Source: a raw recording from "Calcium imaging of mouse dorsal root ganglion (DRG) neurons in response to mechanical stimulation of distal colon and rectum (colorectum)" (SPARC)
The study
The authors keep colorectum, spinal nerves and T12 to S1 DRGs connected ex vivo in warm Krebs solution, stimulate the colorectum mechanically (distension, mucosal shear) and then chemically, and record which DRG neurons respond and where they lie.

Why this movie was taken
It is one of many recordings made to survey responses ganglion by ganglion. It shows the L6 DRG of a female mouse (15.7 weeks, saline group). VGLUT2 sensory neurons express GCaMP6f (brighter when calcium rises). The file name indicates mucosal shear, fluid flow along the colorectal lining (20-30 ml/min in the record); onset is not recorded. Only a small share of the neurons serve the colon. Widefield; top, fluorescence as deposited, reduced in size; bottom, aligned field showing local rise over baseline relative to surroundings (black none, white 4%), lightly smoothed. The bottom panel hides field-wide changes; focus shifts, movement, debris or dust can light it up. 175 frames, 0 to 34.8 s as listed, one in 12 kept, so brief events may be missed; the record's frame rate and pixel size do not fit this file. Scale unknown. Not chosen for its content; it may be uneventful.

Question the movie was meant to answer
Does any neuron in this ganglion change its calcium signal during mucosal shear, and if so where and when?

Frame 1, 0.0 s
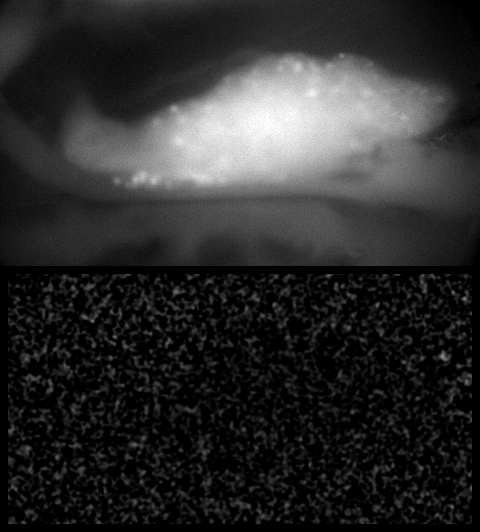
The L6 ganglion is at rest as far as one frame can show: its VGLUT2 sensory neurons hold a steady-looking baseline of calcium, and none stands out convincingly as active. Each soma belongs to a pseudounipolar neuron whose axon splits into a branch to the periphery and a branch to the spinal cord. The somata pack the swollen body of the ganglion, which tapers into paler nerve or root at its ends. Individual cells resolve mainly along its margins, as in the cluster along the lower edge, while out-of-focus GCaMP6f light from deeper cells merges into the central glow. Steady brightness there reflects expression, depth and tissue thickness as well as calcium, so bright somata are not necessarily firing.

Flow along the colorectal lining should deform mechanosensitive endings. In sensory neurons generally, the resulting spikes can invade the soma and open voltage-gated calcium channels, so GCaMP brightens quickly and decays over about a second or more. Few L6 neurons serve the colon, so probably only scattered cells would respond, if any.

The local-rise map is mostly noise. One faint spot lies at the ganglion's tapered tip, but similar signal just beyond the tissue makes slight movement or an edge effect as likely as a neuron. Whether flow has begun is unknown.

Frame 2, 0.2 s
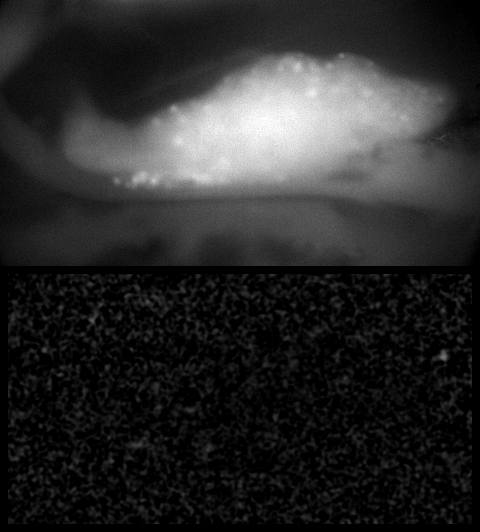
The ganglion stays essentially at rest: no VGLUT2 neuron shows a new calcium rise, and the resolvable somata along both margins keep their brightness. The interval is too short to rule out a slow response, and nothing shows whether flow has reached the colorectal lining.

The one signal that holds is the small spot at the tapered tip, which persists at about the same strength while the patches just beyond the tissue fade into the noise. That makes a neuron there somewhat more plausible than I first suggested. If so, its calcium was already above baseline when recording began, perhaps from ongoing spontaneous firing, since GCaMP6f would not have decayed much in 0.2 s. A slight shift of the tissue edge or focus would look equally steady, so only a later fall or renewed rise would favour activity. A much fainter patch over the lower-edge cluster of somata barely exceeds the noise and is not evidence of firing.

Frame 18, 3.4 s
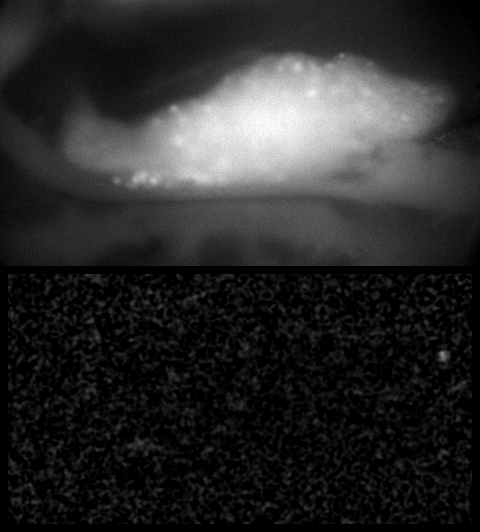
The ganglion as a whole stays quiet for these three seconds: no VGLUT2 neuron shows the abrupt calcium rise expected of a soma newly invaded by a burst of spikes, so there is no sign yet of a response to shear.

The spot at the tapered tip persists throughout, perhaps slightly rounder and stronger at the end but within its own flicker. After a single early burst, GCaMP6f would probably have dimmed clearly by now. If this is a neuron, repeated firing is therefore probably holding its calcium up, and spontaneous activity would do that as well as shear. A constant focus or position offset, or slow drift relative to the baseline, remains equally possible.

The faint patch over the lower-edge somata keeps returning to the same place, so I was too quick to treat it as little more than noise. It has no clear onset or decay, however, and slight movement of these bright, sharply outlined cells could produce it.

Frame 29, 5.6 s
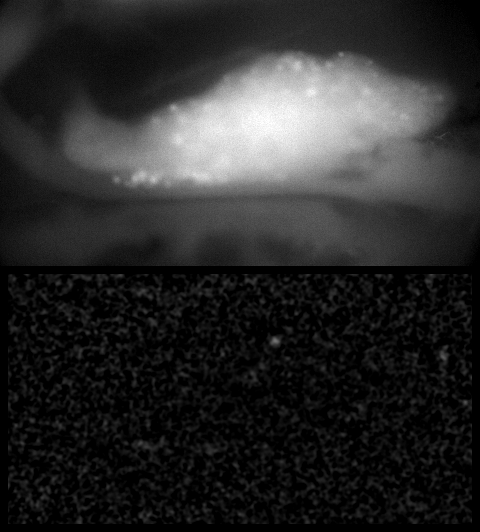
A neuron in the body of the ganglion, just inside the upper margin near its cluster of somata, has probably just taken in calcium, and it does so as the stimulus may be starting. After holding still, the whole ganglion shifts slightly but abruptly between about 5.2 and 5.6 s. Other shear recordings of this ganglion shift at 5 to 7 s too, so flow switching on and tugging the connected tissue is a likely cause, although nothing in this recording marks it.

The compact, soma-like rise is absent at 5.2 s and clear by 5.6 s. That speed suits spikes from deformed colorectal endings invading a soma and opening calcium channels. Traction on the nerve, or spontaneous firing that began by chance, could do the same, and the shift itself could mimic a small rise, so the signal must now grow or decay while the tissue is still. The soma does not stand out in raw fluorescence, as expected if glow from neighbouring and deeper cells dilutes it.

The tip spot weakens just as the ganglion shifts, which makes position a good part of its explanation. The lower-edge patch stays faint and diffuse, without the sharp onset of a firing neuron.

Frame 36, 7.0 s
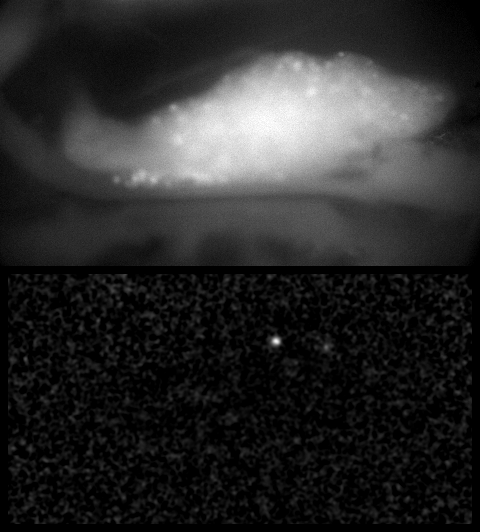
The neuron just inside the upper margin is now convincingly active: its calcium climbs over about a second and stays high to 7.0 s, always at the same compact, soma-sized spot. The ganglion has stopped shifting by about 6 s while the rise goes on growing, so the shift alone cannot produce it. A single spike would probably have begun to fade by now, so a train of spikes is probably reopening calcium channels as fast as the soma clears calcium. The local rise nears the map's 4% ceiling, and glow from other cells dilutes it, so the soma's own change is probably larger. Its start within about 0.2 s of the shift fits shear-driven firing, with spontaneous discharge still possible.

A second, fainter rise emerges from about 5.8 s nearby, farther toward the tapered tip, and becomes more compact by 7.0 s. It may be another neuron recruited slightly later or lying deeper, but is still weak.

The lower-edge patch is lost as the ganglion shifts, and the tip spot fades more gradually, to a trace by about 6.6 s. Both losses follow the change in position, which weakens the case for repeated firing at the tip.

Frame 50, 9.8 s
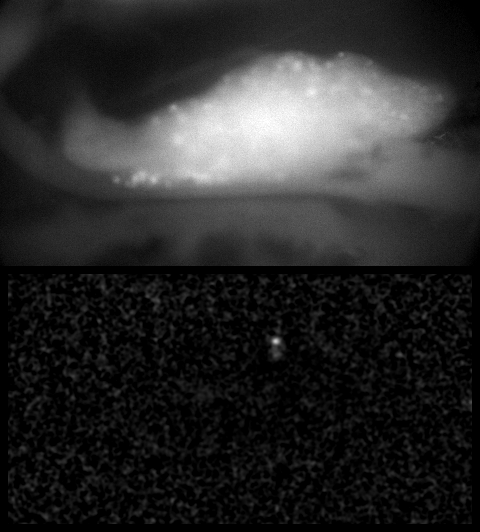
The active neuron inside the upper margin holds its calcium high until about 9.4 s, then starts to lose it, its soma-sized rise being clearly weaker at 9.8 s. Four seconds of elevation far outlasts a single-spike GCaMP6f transient, which in these somata decays in 1 to 2 s [PMC6513768], so a sustained train probably kept calcium entry matched to extrusion and is now slowing. Adaptation of a mechanosensitive ending under steady flow would do this, as would the end of a spontaneous burst; one dimmer frame cannot yet establish a decay.

A fainter rise appears beside it, toward the ganglion's interior, from about 8.4 s and is plainest at 9.8 s. It could be a neighbouring or deeper neuron starting to fire, or perhaps this cell's own stem axon. Slight movement is less likely, since the ganglion holds its position.

The second rise, toward the tapered tip, dwindles almost to noise by about 9.4 s, as a weaker or deeper neuron might after firing briefly. Another weak rise starts at about 8.0 s nearer the tip and holds at roughly 1% to 9.8 s, so a further neuron may be joining, though it is too faint to be sure.

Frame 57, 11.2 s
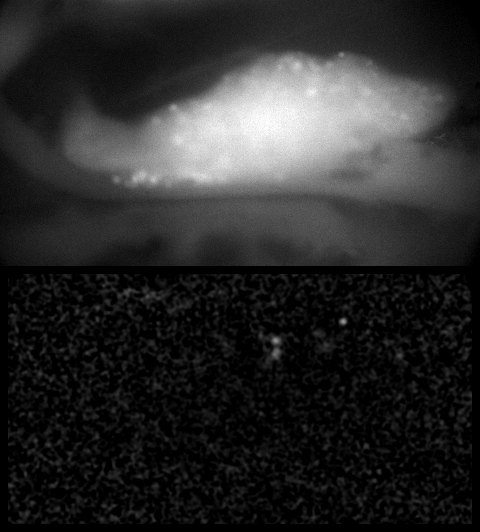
The active neuron inside the upper margin keeps its calcium raised until about 11.0 s and is clearly weaker at 11.2 s. The dimming at 9.8 s was therefore not the start of a steady decay, and its firing probably waxes and wanes rather than simply adapting. The rise beside it, toward the interior, strengthens from about 10.6 s and nearly matches it by 11.2 s. Because one grows as the other falls while both stay in place, two neighbouring neurons now seem likelier than one cell and its stem axon.

Another rise emerges at the upper margin, toward the tapered tip, barely visible at 10.4 s and strengthening to 11.2 s. It falls on a small, bright soma, so a newly recruited neuron is plausible. Faint patches appear outside the ganglion at the same time, but the ganglion does not shift in this interval, so movement is an unlikely source.

Staggered onsets could reflect different shear thresholds, endings that the flow reaches or fatigues at different times, or unrelated spontaneous firing. The weak rise nearer the tip persists without growing much.

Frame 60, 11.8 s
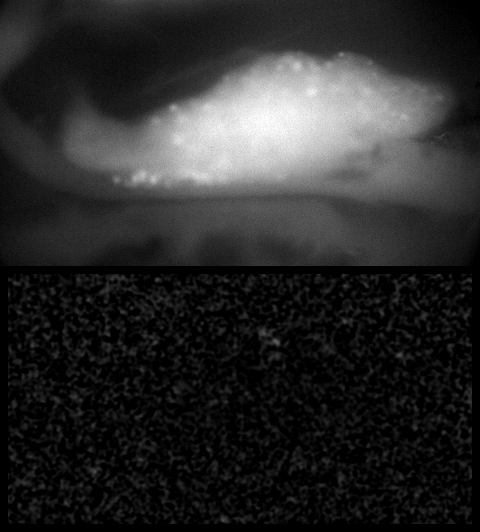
The active neuron inside the upper margin is losing calcium: its rise fades stepwise from 11.2 s and is only a little above noise at 11.8 s. If its spike train has paused or slowed, extrusion and buffering would now outpace entry, and GCaMP6f would dim over roughly this time. Its neighbour toward the interior fades too and is almost gone by 11.8 s. The two falling together weakens my argument that their opposite changes pointed to separate neurons, although two cells could still stop at similar times.

The small soma at the upper margin stays raised at 11.4 s, then sags to a trace by 11.8 s. The ganglion keeps still and its overall sharpness is unchanged, so a brief pause in low-rate firing explains this better than movement or focus.

A faint rise also holds from 11.2 s beside the main neuron, toward the margin and away from the tapered tip. It sits more than a soma's width from the main neuron, so it is probably another cell, but it is still too weak to call a response.

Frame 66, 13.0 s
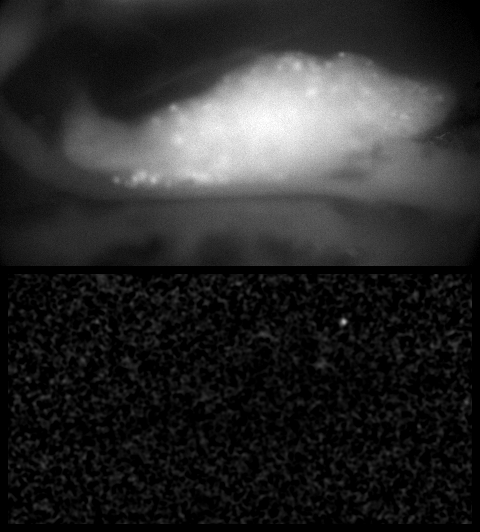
The small soma on the upper margin, toward the tapered tip, takes in calcium again. Its rise is still weak at 12.0 s, sharp by 12.2 s, and still present at 13.0 s with a slight dip on the way. Renewed spiking that reopens its calcium channels would give this quick onset and hold. No patches light up outside the ganglion, which keeps its position. A bright soma deeper in the ganglion looks blurrier by 13.0 s while a faint rise appears beside it, so a slight local focus change there is possible.

The main neuron and its interior neighbour drop to noise or close to it by about 12.4 s, consistent with calcium clearance after their firing slowed or stopped. The fainter site toward the margin does not follow them: it strengthens slightly to about 12.2 s and persists, as a separate neuron firing weakly would. A broad, faint rise deeper in the ganglion, strongest at 12.2 s, fades without becoming soma-like.

That the first responder falls silent while the upper-margin cell continues would fit afferents that adapt at different rates under one stimulus, but also independent spontaneous bouts.

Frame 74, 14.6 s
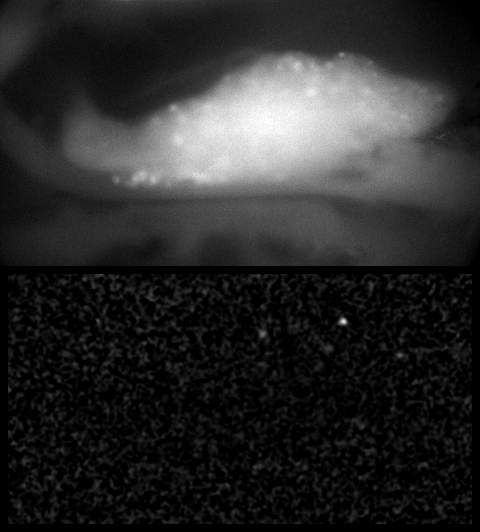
The small soma on the upper margin keeps its calcium raised throughout, with only a slight dip near 14.0 s. Apart from the trough at 11.8 s it has now been elevated for about 4 s. GCaMP6f in these somata returns to baseline within 1 to 2 s of a spike [PMC6513768], so repeated firing is probably renewing calcium entry, each dip marking a gap between spikes or short bursts. A lasting shift of this sharp-edged cell is unlikely, because the ganglion holds its position and other bright somata show no matching rise.

A second site becomes active just inside the upper margin, faint at 14.0 s and compact by 14.4 s. It is the faint site beside the first responder, closer to the margin and farther from the tapered tip. The first responder itself stays at noise, so this is probably a different neuron raising a weak, continuing discharge rather than a second bout of the same cell.

A weaker spot nearer the tapered tip strengthens from about 13.6 s and holds near 1% to 14.6 s, at the same place as the faint rise that began at about 8 s. A weakly or deeply placed neuron is plausible, though somata there look less sharp by 14.6 s.

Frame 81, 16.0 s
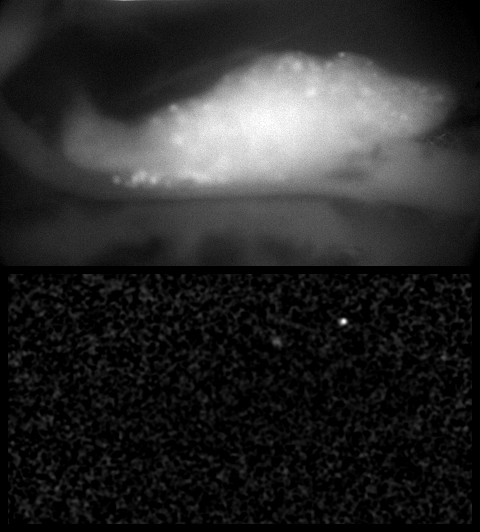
The small soma on the upper margin is still loaded with calcium. Its rise sags slightly around 14.8 to 15.0 s, then recovers from 15.2 s and is stronger by 15.8 to 16.0 s. A fading single-spike transient would not recover, so renewed or faster firing has probably topped up calcium entry. A bright deeper soma blurs again by 16.0 s, but the ganglion holds its position and the sharp lower-edge somata show no matching rise, so focus is unlikely to account for it.

The weak site closer to the margin fades by about 15.0 s and then flickers just above noise. At 15.8 to 16.0 s a faint rise returns slightly more interior, at the very spot of the neuron that was first to respond. That cell is probably beginning a second bout, after more than two seconds at noise, though two weak frames do not yet establish it.

The spot just short of the tapered tip fades toward noise by 16.0 s. The original spot at the tip itself, dark since about 7.6 s, is faintly visible again. Neither shows a neuron-like onset and decay.

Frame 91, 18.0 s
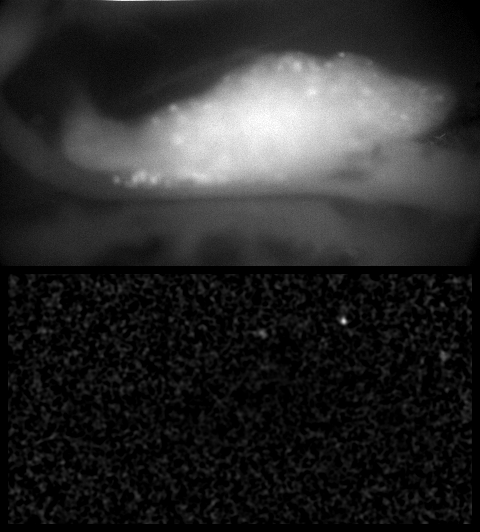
The small soma on the upper margin keeps its calcium raised, probably through repeated firing. Its rise stays strong through 17.8 s, dips and recovers on the way, and is weaker at 18.0 s. Successive peaks come about every second, so low-rate spikes or short bursts whose transients overlap would explain the pattern; in these somata individual transients begin to sum above about 0.5 Hz [PMC6513768].

The neuron that responded first completes a second, weaker bout: its rise builds from 15.8 s, peaks at about 16.8 s at less than half its earlier height and sinks toward noise by 17.8 s. An ending that has adapted but still fires now and then would do this, as would spontaneous bursting. As it fades, the separate weak site closer to the margin and farther from the tapered tip strengthens and holds to 18.0 s. Both occupy the positions they had earlier, so two neurons overlapping in time are likelier than a shift that favours different cells.

The spot at the tip, back since about 15.8 s, waxes and wanes at around 1% without a clear onset. Nothing else joins convincingly.

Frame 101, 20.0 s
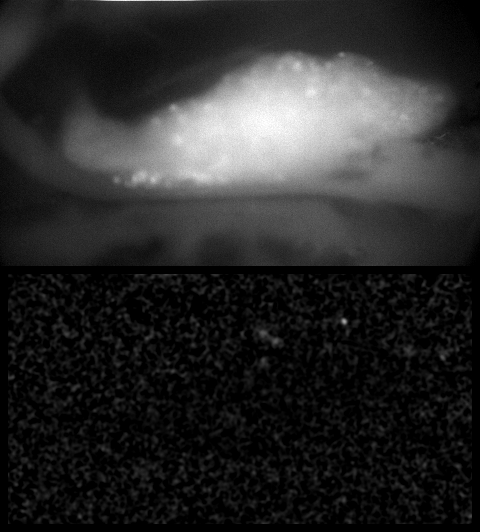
The small soma on the upper margin keeps its calcium raised, now for well over 8 s. It recovers from the 18.0 s dip by 18.6 s, so that drop was not the end of its activity, and repeated spiking is probably still renewing calcium entry. It dips near 19.2 s, recovers by 19.6 s and is weaker again at 20.0 s. The tip spot, compact from 19.0 to 19.6 s, fades in the same frame and the bright deeper soma blurs, so a slight focus change could contribute there, but the same rise and fall has recurred about every second and suits gaps between spikes.

Farther from the tip, the weak site near the margin fades by about 19.0 s, returns by 19.4 s and is joined at 20.0 s by a compact rise just interior to it. That second rise lies exactly where the first responder sits, so this is probably the same neuron starting a third bout. Seeing both spots lit at once confirms two separate sources, probably two neighbouring neurons. A still fainter patch deeper in the ganglion is not distinguishable from noise. Intermittent bouts in one neuron and near-continuous low activity in its neighbour could reflect different responses to the same flow, or independent spontaneous firing.

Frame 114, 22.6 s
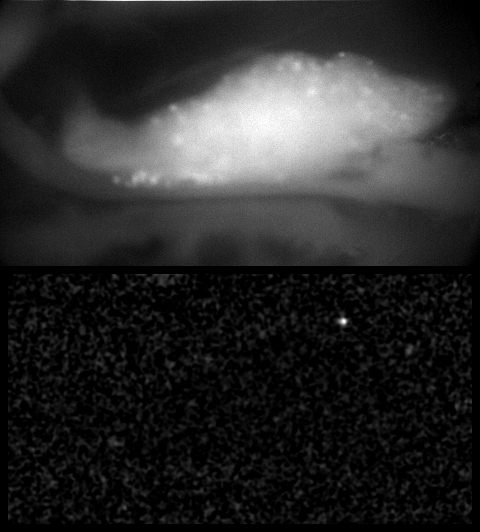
The small soma on the upper margin still holds raised calcium, now for about 12 s, probably because repeated spikes keep its calcium channels reopening. Its rise strengthens from 20.8 s to near the map's ceiling at 21.2 s, almost halves by 21.8 s, and is strong again by 22.2 s. GCaMP6f in these somata can follow individual spikes up to about 4 Hz [PMC6513768], so a pause of under a second followed by new spikes can produce such a swing. The ganglion does not move with it, and neighbouring bright somata do not swing in step, so firing explains it better than focus.

The first responder's third bout is brief: it is still raised with its neighbour at 20.4 s and is back near noise by 21.0 s. The neighbour closer to the margin does not stop with it but stays weakly raised, as a separate neuron would.

A weak rise toward the tapered tip emerges at 21.4 to 21.8 s, peaks at about 22.4 s and is already weaker, too faint to count as recruitment. A just-visible rise at 22.6 s at the outer end of the lower-edge cluster cannot yet be judged.

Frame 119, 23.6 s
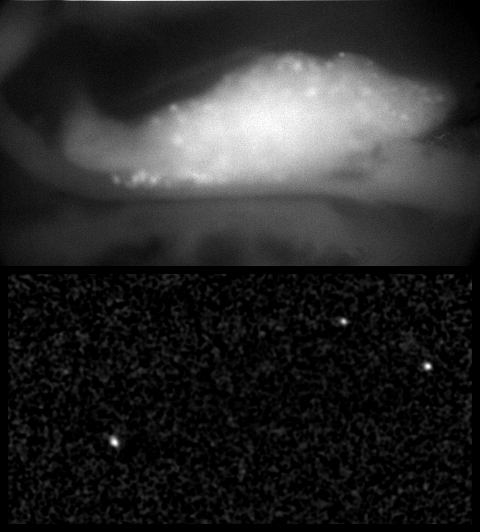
A neuron at the outer end of the lower-edge cluster is taking in calcium. Its rise, barely visible at 22.6 s, becomes compact by 23.0 s and strengthens to 23.6 s. This suits a spike train whose calcium entry adds up faster than the soma clears it. Equally sharp neighbours in the cluster stay dark and the ganglion holds its position, so movement is unlikely. The rise sits near the visible soma's edge, so the active cell could be a neighbour partly hidden beside it.

A second compact rise near the tapered tip is clear by 23.2 s and strong by 23.6 s. Its size, several percent of the local fluorescence, is more than a slight change in sharpness gives other somata, so a second recruited neuron is likely. It is not the tip spot seen earlier, which stays dark.

The small upper-margin soma stays high until 23.4 s, then weakens at 23.6 s, too briefly to show that firing has slowed. Near-coincident recruitment of two distant neurons so long after the ganglion's shift at 5.4 s could reflect a late or cumulative effect of flow, such as filling or contraction of the colorectum, or chance spontaneous firing.

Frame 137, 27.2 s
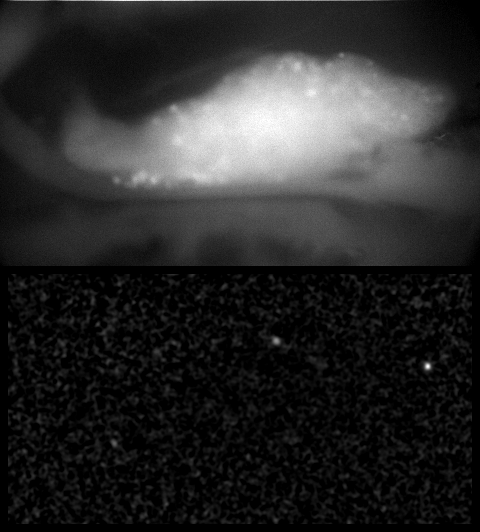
The neuron at the outer end of the lower-edge cluster fires in two bouts. Its rise peaks near 23.8 s, falls to about a quarter of that by 25.0 s, rebuilds to a stronger peak at 26.0 s, then fades to a trace by 27.2 s. Calcium entry outpacing clearance and then losing to it would produce such second-long swings. The sharp neighbouring somata stay dark and the ganglion holds still through both bouts, so movement is not a good explanation.

The neuron near the tapered tip keeps its calcium raised for about 4 s, dipping to less than half only at 26.0 s and then recovering, so sustained firing with one pause is likely.

The small upper-margin soma finally loses its calcium after about 16 s, weakening at 25.4 s and reaching noise by about 26.6 s. Because it stays dark while the tip recovers, its firing probably stopped. From 26.2 s the neuron that responded first, inside the upper margin, lights up again at its original position, a fourth bout about half as strong as the first.

These bouts are not synchronised. Afferents with different thresholds and adaptation could behave so under one stimulus, but so could neurons discharging spontaneously.

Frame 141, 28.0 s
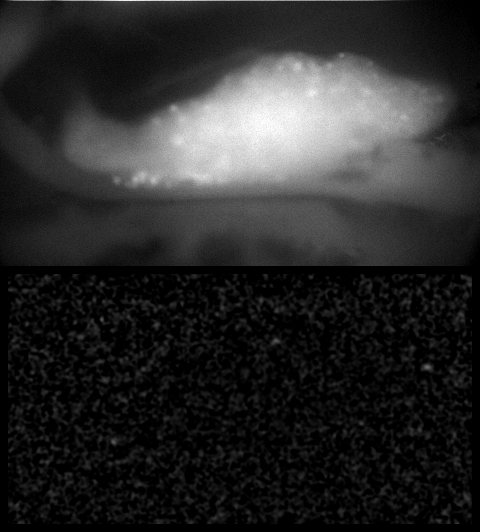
The neuron near the tapered tip and the first responder, inside the upper margin, both lose their calcium signal in this interval, and the stimulus may be ending. From about 27.2 s the whole ganglion shifts abruptly back toward its starting position, roughly 22 s after it moved away. Other shear recordings of this ganglion also shift near 27 to 29 s, so flow being switched off is a likely cause, though nothing here records it.

The tip neuron stays strong to 27.4 s, then dims frame by frame to a faint, slightly spread trace at 28.0 s. The first responder's rise is steady to about 27.6 s and has halved by the end. If endings stop firing when flow stops, buffering and extrusion would overtake calcium entry, and GCaMP6f could plausibly dim this fast. The same shift moves the tissue slightly and blurs the debris beside the tip, so it may exaggerate both falls.

Not everything ends with the shift: the upper-margin soma had already fallen silent, and the neuron at the outer end of the lower-edge cluster was already down to a weak trace, which it keeps. No new neuron joins.

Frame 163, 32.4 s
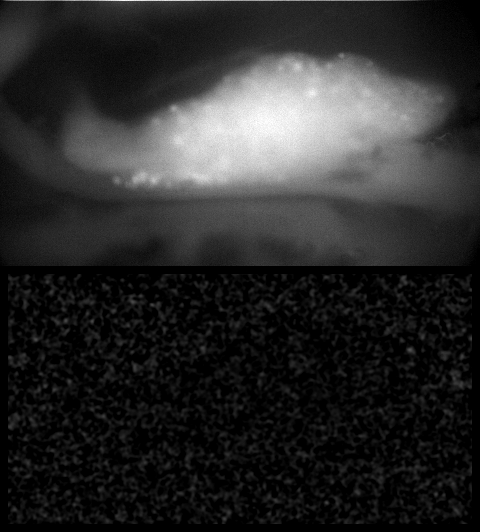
The ganglion falls quiet: the three neurons still showing traces at 28.0 s (near the tapered tip, inside the upper margin and at the outer end of the lower-edge cluster) are all at or close to noise by about 29 s, and none clearly recovers by 32.4 s. If their spike trains have stopped, calcium extrusion and buffering would bring the somata back to baseline, and GCaMP6f could lose such weak remnants this quickly. The lower-edge trace was therefore not the lasting plateau it seemed at 28.0 s.

The resolvable somata keep their basal fluorescence, so the silence reflects missing calcium rises rather than a general loss of signal. It follows the ganglion's return shift within about 2 s, which favours flow having stopped. Endings adapting, or several spontaneous bouts lapsing by chance, remain possible.

A weak rise returns inside the upper margin for about a second around 31.6 s, at the site closest to the margin, too faint to count as renewed firing. Faint patches around the tip at 32.4 s extend beyond the tissue, so movement or noise explains them at least as well.

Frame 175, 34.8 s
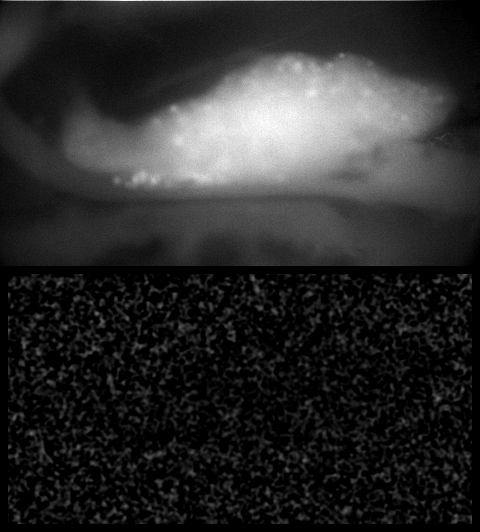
The ganglion stays quiet to the end of the recording: no VGLUT2 neuron shows a soma-like calcium rise, and the faint patches around the tip come and go without developing into one. The previously active neurons have now been at noise for about 6 s, apart from brief specks. They have therefore probably stopped firing rather than paused between bouts as short as those seen earlier, though single spikes or weak activity in deep cells could still go undetected. The stronger speckle at 34.8 s covers tissue and bath alike, so it is noise, not widespread recruitment.

Several somata look slightly softer by 34.8 s, yet none lights up, which modestly weakens focus change as a general explanation for the earlier rises.

Overall, a few scattered neurons raised calcium between about 5.4 and 28 s, most convincingly inside and on the upper margin, at the outer end of the lower-edge cluster and near the tip. Almost all of this falls between the ganglion's abrupt shift at about 5.4 s and its return from 27.2 s, a window that may well be the flow. Their staggered bouts still leave spontaneous firing possible, and only a recorded flow signal would settle it.

